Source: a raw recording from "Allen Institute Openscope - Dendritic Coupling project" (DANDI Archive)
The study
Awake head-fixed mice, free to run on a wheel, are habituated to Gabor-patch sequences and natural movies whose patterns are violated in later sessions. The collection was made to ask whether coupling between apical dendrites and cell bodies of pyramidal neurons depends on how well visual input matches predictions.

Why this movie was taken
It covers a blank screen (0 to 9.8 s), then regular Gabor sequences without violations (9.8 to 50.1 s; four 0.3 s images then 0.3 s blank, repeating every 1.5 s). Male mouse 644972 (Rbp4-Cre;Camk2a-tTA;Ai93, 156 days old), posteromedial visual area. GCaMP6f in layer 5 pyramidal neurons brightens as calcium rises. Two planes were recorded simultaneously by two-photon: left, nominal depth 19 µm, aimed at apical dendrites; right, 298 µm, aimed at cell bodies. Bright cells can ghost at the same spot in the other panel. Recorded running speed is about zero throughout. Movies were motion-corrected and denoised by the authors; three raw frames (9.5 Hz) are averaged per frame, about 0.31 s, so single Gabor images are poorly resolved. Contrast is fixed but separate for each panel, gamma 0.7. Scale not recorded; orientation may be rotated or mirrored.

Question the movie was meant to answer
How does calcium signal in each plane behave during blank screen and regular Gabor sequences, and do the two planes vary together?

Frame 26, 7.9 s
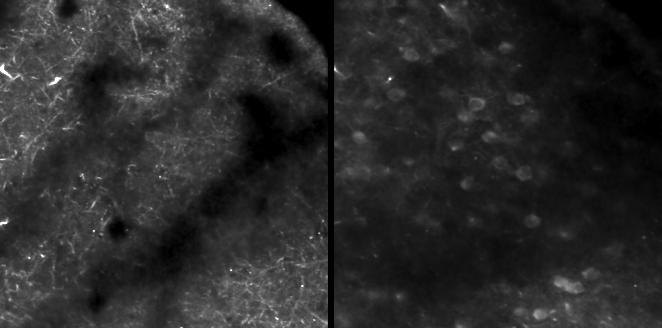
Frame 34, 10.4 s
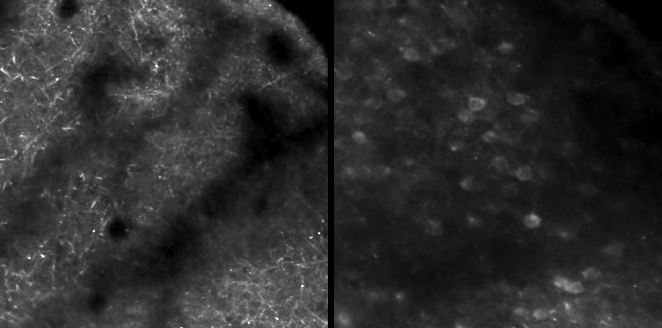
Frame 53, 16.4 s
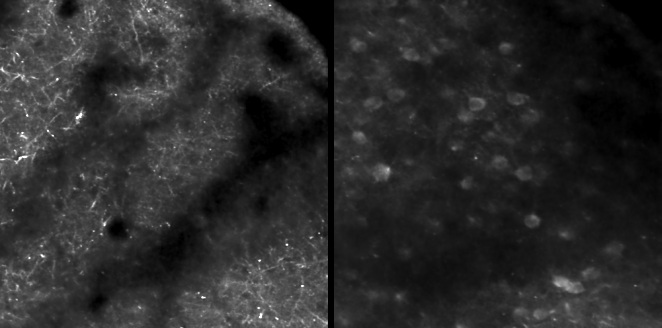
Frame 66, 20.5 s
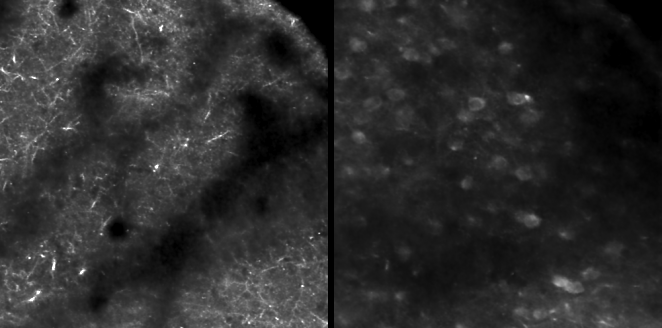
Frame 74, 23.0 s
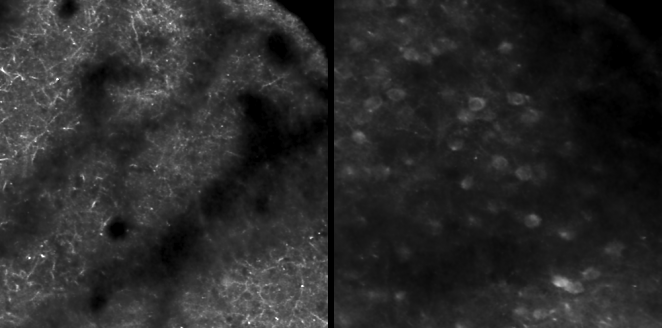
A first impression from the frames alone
A diffuse deep glow recurs at all three flares of the outer-edge tuft pair and may be the out-of-focus soma of that neuron. Seen: the two outer-edge tuft segments flare together near 7.9, 25.5 and 43.8 s. The close-ups show a broad haze in the same part of the deep plane at 7.9-8.5, 25.5-25.8 and about 43.5-44.1 s, and it is weak or absent in most other displayed frames. At 8.5 s the haze is still strong although the tuft pair has begun to fade, which is the order expected if a soma clears calcium more slowly than a thin branch. The patch is much broader than the segments and lies elsewhere, so it is not their point-for-point ghost. The notes treated the first haze as unrelated and the summary said no soma was active each time. Inference: the haze is a blurred soma or basal arbor above or below the imaged plane. The tuft pair would then not be an isolated dendritic event but part of a coupled neuron missed by sharp-soma criteria. Local neuropil sharing the same input is the main alternative.

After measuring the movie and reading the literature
Blurred deep glow tracks one tuft branch pair
In six clear cases and one weak one out of seven over two days, when a particular bit of surface dendrite lit up a blurred patch about 280 micrometres deeper lit up too, so these flashes probably belong to a neuron whose deep part lies just out of focus, although no anatomical link was traced.

The question is whether a tuft pair that flares three times is an isolated dendritic event or the distal end of a neuron whose body is out of focus. First the limits: there was no z-stack, traced trunk or full session, so the physical link and the identity of the patch as a soma are untested.

The observation holds. The two segments rise together (r = 0.97) three times. A blurred deep patch about 85 pixels away brightens each time. Two sharp cells on its flanks fire at other times; once they, the soma above and the neuropil are regressed out, the patch shows exactly three events, all at the flares, even when detected without reference to the tuft. Of 1,299 deep patches, only 4 rose at all three flares, and all 4 lie in this haze. It is not crosstalk: the tuft plane is silent there, and the pair's ghosts are separate spots.

The main test was a prediction. In the previous day's movie of the same field, registration places the same branch in view and the patch half cut off by the edge. The predicted patch was the best deep match (r = 0.85, no circular shift as high). It rose clearly at three of four flares and weakly at one, with no event of its own. Over two days that is six of seven, with no haze-only events.

Some results speak against a tight link. The weak seventh case fails a blind threshold. In the main movie the brightest pair flare has the dimmest haze. On the earlier day another deep region also correlates (r = 0.70), so separate cells can be co-active; but it has other events and does not follow the pair in the main movie, whereas the haze does on both days.

The patch is wider and dimmer than sharp somata (21 against 9-14.5 pixels) and decays like a sharp cell, more slowly than the branches once clipped pixels are left out. Averaging to 0.31 s makes the apparent one-frame lag insecure. Averaging and denoising cannot explain an offset patch in the other plane.

I infer that haze and pair are one neuron (about 80%), and less securely that the patch is mainly perisomatic (about 60%). A synchronised neighbour is not excluded.

The biology is expected: in reconstructed layer 5 neurons only 1.4% of tuft events lacked a somatic event (PMC6974354). No paper on this dataset was found. What is left is a caution from one branch pair in one mouse: a tuft event without a sharp active soma should not be counted as uncoupled before looking for a blurred one.

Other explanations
1. Another cell or local neuropil sharing input (about 0.15). For: diffuse patch; only 7 flares; amplitudes do not scale in this movie; one day-before flare has almost no haze; in the day-before movie other deep regions also correlate, up to r = 0.70 at (176,168) with 25 grid sites above the shift threshold, so co-activity of separate cells occurs. Against: that region has its own events (frames 8-10, 38-39, 142) and does not follow the pair in the main movie (r = -0.10 to -0.12), while the haze follows it on both days. Ring neuropil r = 0.13.
2. Basal, oblique or trunk dendrites of the same neuron, soma elsewhere (about 0.2, within the same-neuron reading). For: irregular outline, satellites at (209,20) and (174,4). Not excluded.
3. Tuft-plane crosstalk (<0.02): offset about 85 px, nothing there in the tuft plane.
4. Spill from sharp cells A or B (<0.02): r with pair 0.06 and 0.00; A is only decaying at the third flare.
5. Chance or stimulus locking (<0.02): first flare in blank screen; no shift matched on either day.
6. Processing (<0.02): three-frame averaging and denoising act within a plane and can smear time, so the one-frame lag is not secure, but they cannot create a patch at an offset place in the other plane on two days. Display clipping does alter the tuft time course and was avoided. The excerpt (about 50 s of a session over an hour) could flatter the count of exclusive events.

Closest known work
PMC6974354 (Francioni et al. 2019; passages opened), the nearest. Same: layer 5 tuft transients in awake mouse visual cortex nearly always have somatic partners; only 1.4% of tuft events lacked one. Differs: V1, in-focus somata, z-stack reconstruction; here PM, dense label, link by timing and repeat across days only. Left as new: only this instance, and the use of an out-of-focus patch to find a candidate partner.
PMC10860604 (passages opened): similar stimuli and project, compartments recorded separately.
PMC10192216 (not opened; listing only): data descriptor for OpenScope somata and dendrites.
PMC5823956 (FISSA; not opened; abstract opening only): out-of-focus fluorescence contaminates ROIs; here it is used as evidence.

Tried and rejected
A whole-patch haze trace gave only r = 0.52-0.54 because cell A's firing entered it; replaced by a core with neighbours regressed out, then by a blind robust fit, since the first fit excluded flare frames. My first count of 4 of 4 for the day before is reduced to 3 clear and 1 weak by that blind test. The all-pixel tuft trace was rejected for timing because 94 of 165 pixels clip. A registration attempt failed on a library argument and was redone, then refined locally. In the day-before movie an apparent haze-only rise at frame 107 vanished after regression; a large tree beside the branch is another source (r = 0.29). The uncleaned-patch scan of the day before found no deep patch passing z > 6 at all four flares, the haze included. An automatic scan for deep partners in six movies (for example 10 of 16 clusters here at p < 0.05) does not separate ghosts, sharp somata and haze and is not used as a rate.

